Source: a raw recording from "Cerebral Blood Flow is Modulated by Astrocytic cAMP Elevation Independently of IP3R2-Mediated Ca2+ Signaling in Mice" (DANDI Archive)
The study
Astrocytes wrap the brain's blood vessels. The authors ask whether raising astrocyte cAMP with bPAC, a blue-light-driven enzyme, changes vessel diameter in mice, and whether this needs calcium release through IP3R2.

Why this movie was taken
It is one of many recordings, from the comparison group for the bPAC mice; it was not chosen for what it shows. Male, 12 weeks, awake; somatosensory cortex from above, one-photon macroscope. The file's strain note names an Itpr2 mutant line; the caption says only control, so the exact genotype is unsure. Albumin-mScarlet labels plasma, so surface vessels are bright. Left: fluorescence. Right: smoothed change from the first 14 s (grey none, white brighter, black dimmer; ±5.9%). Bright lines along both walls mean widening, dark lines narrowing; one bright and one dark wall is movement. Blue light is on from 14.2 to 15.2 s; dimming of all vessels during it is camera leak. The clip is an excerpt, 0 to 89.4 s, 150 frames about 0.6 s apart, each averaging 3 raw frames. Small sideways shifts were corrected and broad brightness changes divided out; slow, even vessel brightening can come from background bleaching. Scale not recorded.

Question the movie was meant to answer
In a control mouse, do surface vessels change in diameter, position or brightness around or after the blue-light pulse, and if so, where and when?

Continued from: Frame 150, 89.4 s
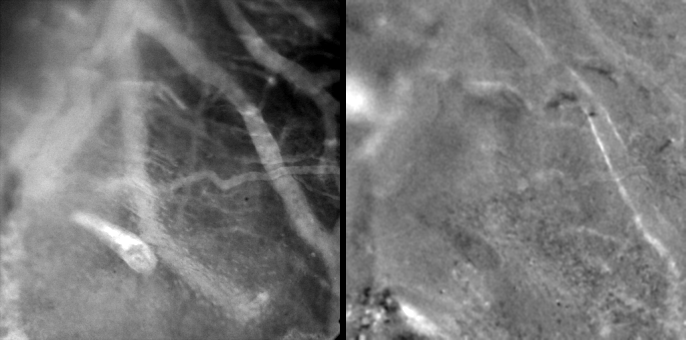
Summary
Surface vessels of the awake somatosensory cortex carry albumin-mScarlet plasma. A slim, winding vessel, probably a pial arteriole, repeatedly changed calibre, while broad trunks, probably veins, mainly changed in brightness. The arteriole was narrow by 10.2 to 11.4 s and widening by 13.2 s, before the light at 14.2 s. That dilation peaked at 15.6 to 17.4 s, about 26% above average beyond the vein and 18% on the near side, and ended by about 22 s. Further narrowing came at 29.4, 43.2 and 57.6 to 69.6 s, and further dilation at about 50 to 51, 72 and 83 to 85 s. Cycles of smooth-muscle tone, modulated by arousal, probably drive these swings.

In the draining network, bright and dark bands appeared and vanished within seconds, best explained by plasma-rich and red-cell-rich blood from different feeders running in unmixed streams. The far trunk filled with a long-lasting band from 12.6 to about 22 s and another that built up by 64.8 s and was nearly gone by 69.6 s. Small tissue movements began at 17.4 and 49.2 s, each under a tenth of the arteriole's width.

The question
Partly answered. Diameter, position and brightness all change around and after the pulse, but none of the changes can be assigned to light. The arteriole widened most steeply during the light, yet it was already wider than average at 13.2 s. A similar dilation came with movement at 50 to 51 s (21% and 18%), and others of about 15 to 17% beyond the vein came at 72.0 and 84.6 s. The vessel is near baseline at 25.8 and 89.4 s, so there is no lasting light response. An added light effect between 14 and 22 s remains possible; blue light alone can dilate surface arterioles [PMC5290324]. Position changed slightly from 17.4 s, about 2 s after the light. The far trunk's band began before the light. The crossed vein's one-sided line (18 to 23, 49 to 58 and 81 to 89 s) is not clear widening. In another control mouse the tissue jolted and a surface vessel widened about 9% during and just after its pulse, so a startle response is also plausible. One trial, without an unlit control, cannot separate light from vasomotion or arousal.

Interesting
1. The side tributary and far trunk show travelling bands: the hooked branch brightens before the tributary at 76 to 77 and 85.8 to 86.4 s, and a dark band follows at 87 to 89 s. Local haematocrit may fluctuate as capillary beds change flow. I am fairly sure of the direction, which holds over the whole movie, and moderately sure of the cause. Labelling red cells separately and imaging faster would test this.

2. The arteriole's dilations near the pulse, 50 s and 84 s each came with a bright band entering the far trunk's outer end and a one-sided bright line in the crossed vein, which tends to follow by one to three seconds. Arteriolar relaxation or arousal may redistribute venous inflow and even reverse flow in that trunk stretch. My confidence is moderate for the link and low for the reversal. The small winding vessel beside the vein is not the line's source: brightness moves through it away from the vein and hardly follows the line. Two-photon line scans of flow direction would decide.

3. The arteriole's stretch beyond the vein led dilation at 72.0 and 82.2 to 83.4 s, by roughly 0.3 s on average, and swung more widely than the near stretch. Vasomotion may start locally and spread along the wall. My confidence is low at this frame rate. Smooth-muscle calcium imaging with diameter traces along the vessel, plus pupil and movement recording, could test this.

